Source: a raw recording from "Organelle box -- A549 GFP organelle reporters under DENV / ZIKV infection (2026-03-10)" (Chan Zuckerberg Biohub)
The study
Live A549 human lung adenocarcinoma cells, each well carrying one GFP-tagged organelle marker, were imaged in 3D every 6 hours on a spinning-disk confocal, in two uninfected replicate wells, one Dengue-virus well and one Zika-virus well. With this marker, 31 uninfected, 16 Dengue and 15 Zika fields were filmed.

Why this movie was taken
It is one field of uninfected control well B3, part of a systematic collection for comparing organelle markers with and without infection; it was not chosen for any event. Left: GFP-tagged ACTB, a marker for the actin cytoskeleton, as a maximum projection that may not span the cells' whole depth, shown with gamma 0.7 and fixed contrast; the brightest parts can saturate. Right: label-free phase, one plane, reconstructed from brightfield. There is no nuclear, membrane or infection channel. Scale 0.353 µm per pixel, so each panel is about 210 µm wide. Only 4 frames, at 0, 6, 12 and 18 h after the first; cells can move, divide or detach unseen between them. No correction for bleaching, drift or focus was added. Fields of one well may overlap and are not independent replicates.

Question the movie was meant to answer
Without virus, what do the cells' number, shape, position and ACTB signal look like over 18 h, as a baseline for the infected wells?

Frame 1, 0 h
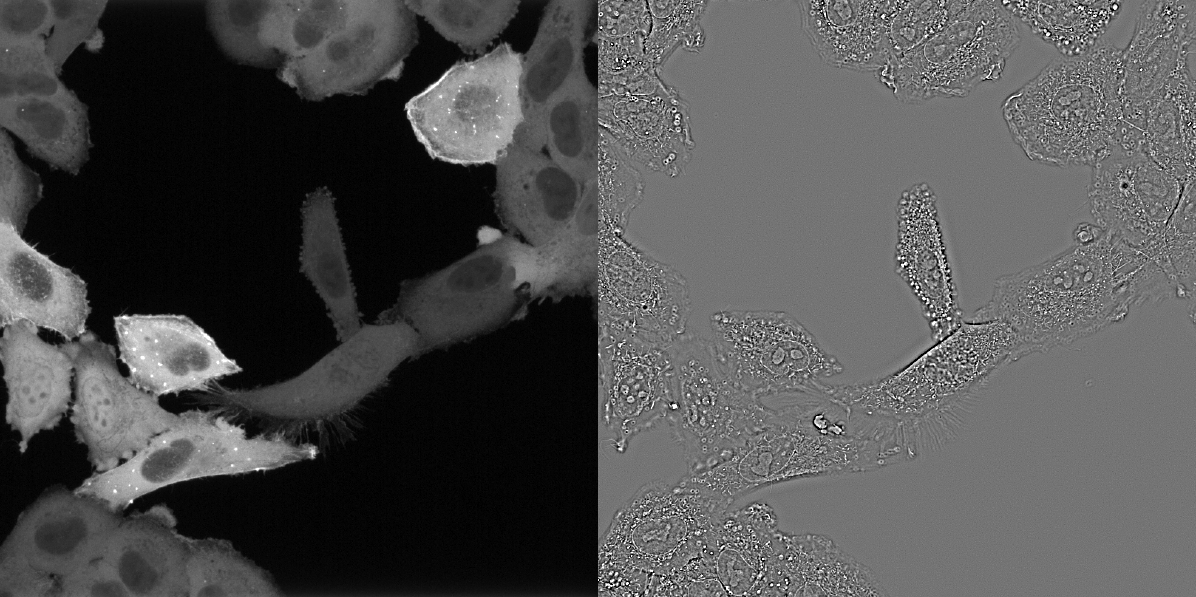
These A549 cells, an epithelial line from lung adenocarcinoma, are subconfluent: they sit in islands around bare substrate, joined by a thin chain of cells across the gap. Beta-actin cycles between soluble monomers and filaments. Filament growth pushes the cell edge forward, while myosin pulling on filaments anchored at adhesions shapes and retracts the cell body. The series asks how far uninfected cells spread, move, multiply and change ACTB signal over 18 h, the baseline for judging Dengue and Zika effects.

ACTB-GFP level varies greatly between neighbours, probably reflecting differences in expression of the tagged protein, so brightness alone does not measure a cell's total actin. Much of the signal is diffuse, consistent with a large soluble pool, and most nuclei are darker than the cytoplasm. The brightest cells also concentrate ACTB at their margins and in cytoplasmic puncta of unknown identity, possibly small actin assemblies or aggregates of the tagged protein.

The curved bridging cell has a smooth, concave edge, suggesting tension between its attachments, and fine fibres along its opposite edge. These could be retraction fibres left as it withdrew or filopodia; one frame cannot decide. A narrow, knobbly-edged cell touches it, poorly spread but not visibly disintegrating.

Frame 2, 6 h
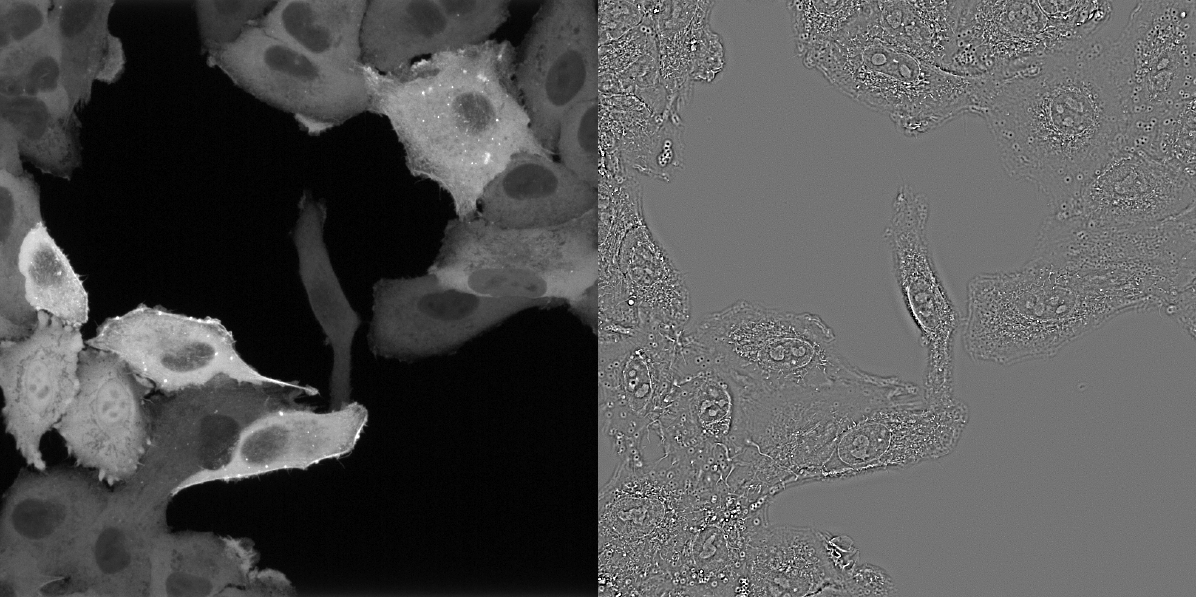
The bridge has come apart and the cells have rearranged, as expected of motile A549 cells with free substrate beside them, but a weaker link is already forming. The bridge's right-hand cell now ends in a broad free edge. The curved cell has left the gap, and a dim cell now lies between the two bright cells of the left island. It is probably the same cell, pulled in after losing its hold, but a neighbour from the island below could also have moved in unseen.

The lower bright cell has moved bodily into the gap: its nucleus has shifted about 35 µm, its rear by a similar distance and its front by roughly 20 µm. Rear release has therefore kept pace with protrusion, leaving the cell slightly shorter, with a broad front and a tapered tail. The other bright cell there has a thin process, while the one in the right island has spread widely and met the upper island, its ACTB margin less sharply marked.

The narrow cell has lengthened and smoothed its edge, so it was not dying. Its lower end now reaches the advancing cell's front, and fine strands cross the few micrometres to the free-edged cell. ACTB puncta persist in cells that still move and spread.

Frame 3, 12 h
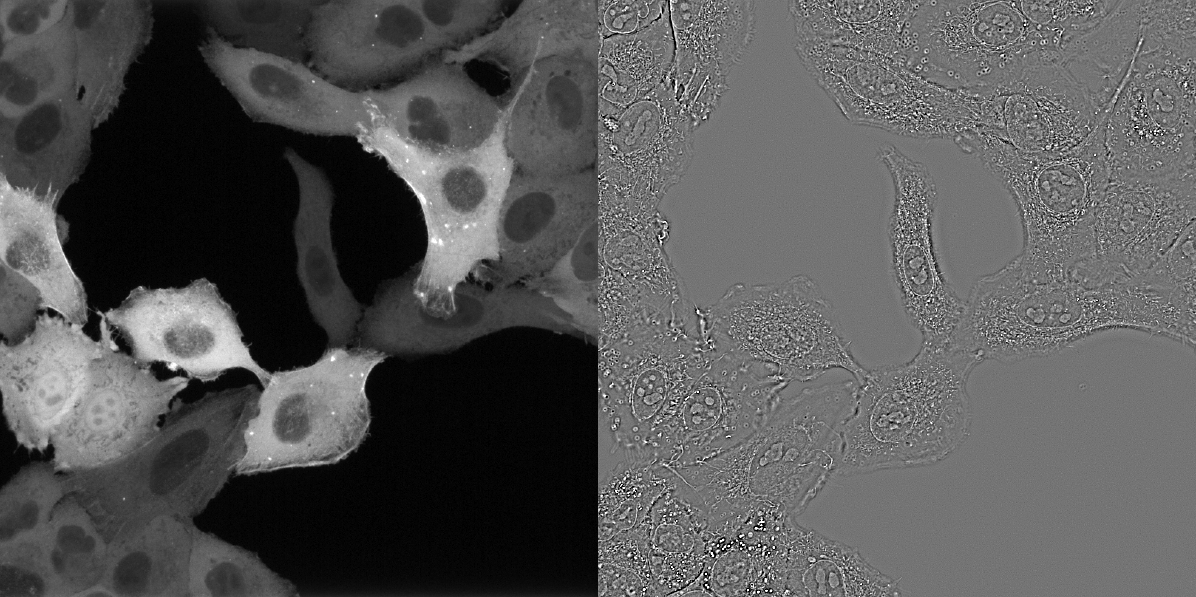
The narrow cell's slender link has become a broad contact that closes the gap. The lower bright cell has stopped advancing: its leading margin has barely moved, while its rear has pulled in by about 25 µm and its nucleus has shifted about 14 µm forward. It has rounded out rather than travelled on, perhaps because contact with cells ahead limits protrusion. Its forward corner has extended to meet the right island's free-edged cell, which also now abuts the narrow cell, while the other bright cell reaches its back through a short process.

The right island's bright cell has changed from broadly spread to stretched between neighbours. ACTB lines its smooth, concave free edge, consistent with contractile actin pulling between anchored ends. Its lower end forms a ribbed foot overlapping the neighbour's nucleus, probably bundled filaments in a protrusion crawling over or under that cell; the projection hides which. Its frayed upper end could be protruding or retracting.

No mitotic or disintegrating cell is evident, though six hours could hide a division. Overall, uninfected cells change shape and contacts substantially while ACTB puncta persist.

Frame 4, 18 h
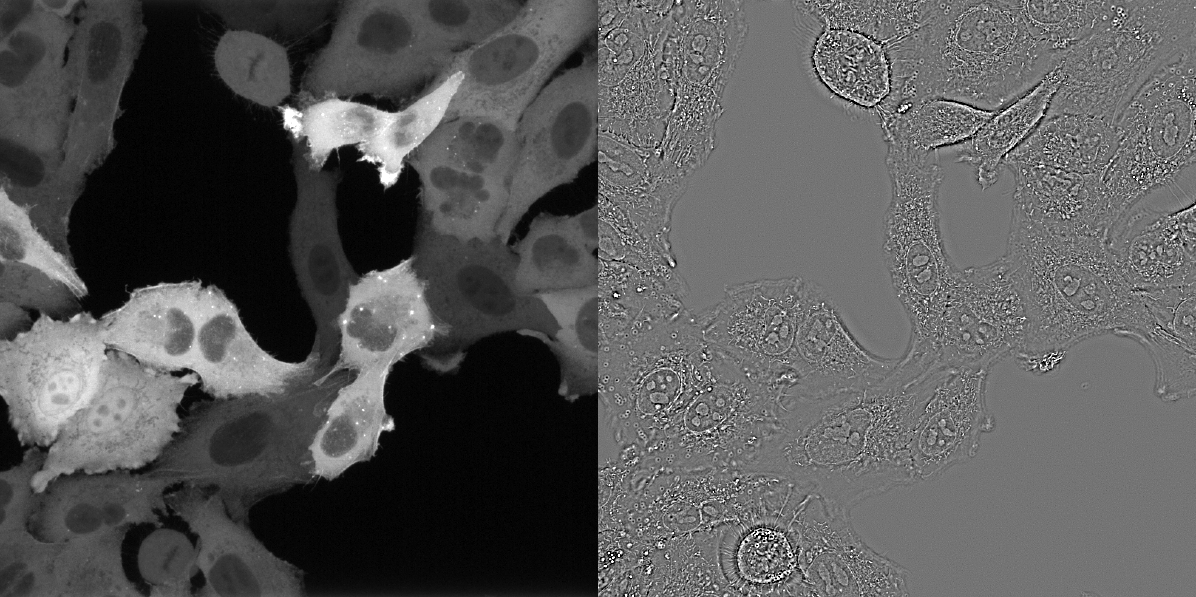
Uninfected cells are now proliferating. Two dim cells, one at the upper island and one in the lower-left island, have rounded up, with thin retraction fibres around them and a dark central bar. The bar is probably a metaphase plate excluding ACTB; rounding fits the cortical contraction known in mitosis.

Three places that each held one bright cell now hold two nuclei of similar ACTB level, suggesting unseen divisions. The advancing cell is replaced by two cells joined at a narrow waist, and the right island's stretched cell by two small, compact ones higher up, its ribbed foot gone. Their dazzling, ragged margins may be ruffles or blebs during respreading, though thickness also adds brightness. The left pair shows no clear boundary, so it could be one binucleate cell. Puncta persist in all three pairs.

The narrow cell has widened and extended to the upper pair with its nucleus nearly still, so it spread rather than migrated. In the lower-left island one cell has a large and a small nuclear body, distinct in both ACTB and phase, so nuclear abnormality occurs without virus. A cell beside the upper pair shows clusters of lobed ACTB shadows, but phase does not resolve matching nuclear outlines, and cytoplasmic ACTB lying over a nucleus can mimic lobes.

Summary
These uninfected A549 cells probably use actin filament assembly to extend their edges, and myosin contraction to retract and reshape their bodies. Contacts with neighbours and substrate seem to influence which shapes last. At 0 h a thin cellular bridge joined islands around bare substrate. By 6 h it had broken: its right-hand cell kept a broad free edge, while the curved cell had probably been drawn into the left island. A bright cell moved bodily into the gap, its rear keeping pace with its front, and the narrow cell already reached it. By 12 h that front had nearly stopped, the rear had drawn in about 25 µm, and contacts around the narrow cell had broadened across the gap, while another bright cell stretched between neighbours with ACTB along its concave edge. By 18 h two cells had rounded up, probably in metaphase, and three bright single cells appeared to have become pairs. The narrow cell spread farther, to the upper pair, with little nuclear movement. ACTB puncta persisted throughout, including in all three pairs. Neither migration paths nor cytokinesis was caught between frames.

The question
Partly. Uninfected cells remain attached and active. They cover about 48, 55, 62 and 67% of the field at successive times, through spreading, entry, division or a mix. Shapes and contacts change in every interval, one nucleus shifts about 35 µm between 0 and 6 h, and others barely move. Visible nuclei number roughly 26 or 27 through 12 h and about 30 at 18 h by eye, consistent with three new pairs, but cells crossing the field edges prevent a net growth rate. No cell clearly disintegrates. ACTB stays mostly diffuse and very uneven between cells, with margins and puncta that persist or rearrange. Average signal per covered area is steady, so total field brightness rises mainly because cells cover more ground; thickness and saturation limit cell comparisons. Infected wells must therefore exceed substantial normal variation, and one field cannot define that range.

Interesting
1. Two adjacent left-island cells keep nuclear ACTB about 1.2 to 1.5 times their cytoplasmic level in all four frames, unlike most neighbours, with nucleolus-like bodies visible. One also brightens by roughly half or more in nucleus and cytoplasm while the other changes less, which thickness could explain. They could be sisters with more nuclear actin, for example through weaker export by exportin-6 (reviewed for other cells in PMC6694222), or contain a GFP fragment that enters nuclei. The pattern is fairly secure, its cause unknown. Single-slice imaging, fractionation with GFP and actin blots, and a nuclear actin probe would test this.

2. The three apparent divisions and two mitotic-looking cells cluster at the end of this field. Well-wide synchrony is unlikely: another field of the same well has a rounded, mitotic-looking cell at 0 h and one with a plate-like bar at 18 h. Chance or local relatedness suffices. Confidence is moderate for division, low for any synchrony. Imaging every 10 minutes with a nuclear or cell-cycle reporter across many fields would tell.

3. Lobed nuclear shadows in ACTB need care. In the lower-left island phase confirms a large and a small nuclear body at 12 and 18 h, perhaps in the same cell. In the upper right at 12 h, and the upper island at 0 h, the shadow is lobed but phase shows one smooth oval, so cytoplasmic ACTB over the nucleus may create the lobes; the clusters at 18 h are unresolved. Nuclear lobing scored from ACTB alone could therefore be mistaken for an infection effect. DNA, lamin and membrane labels with single slices would distinguish these.

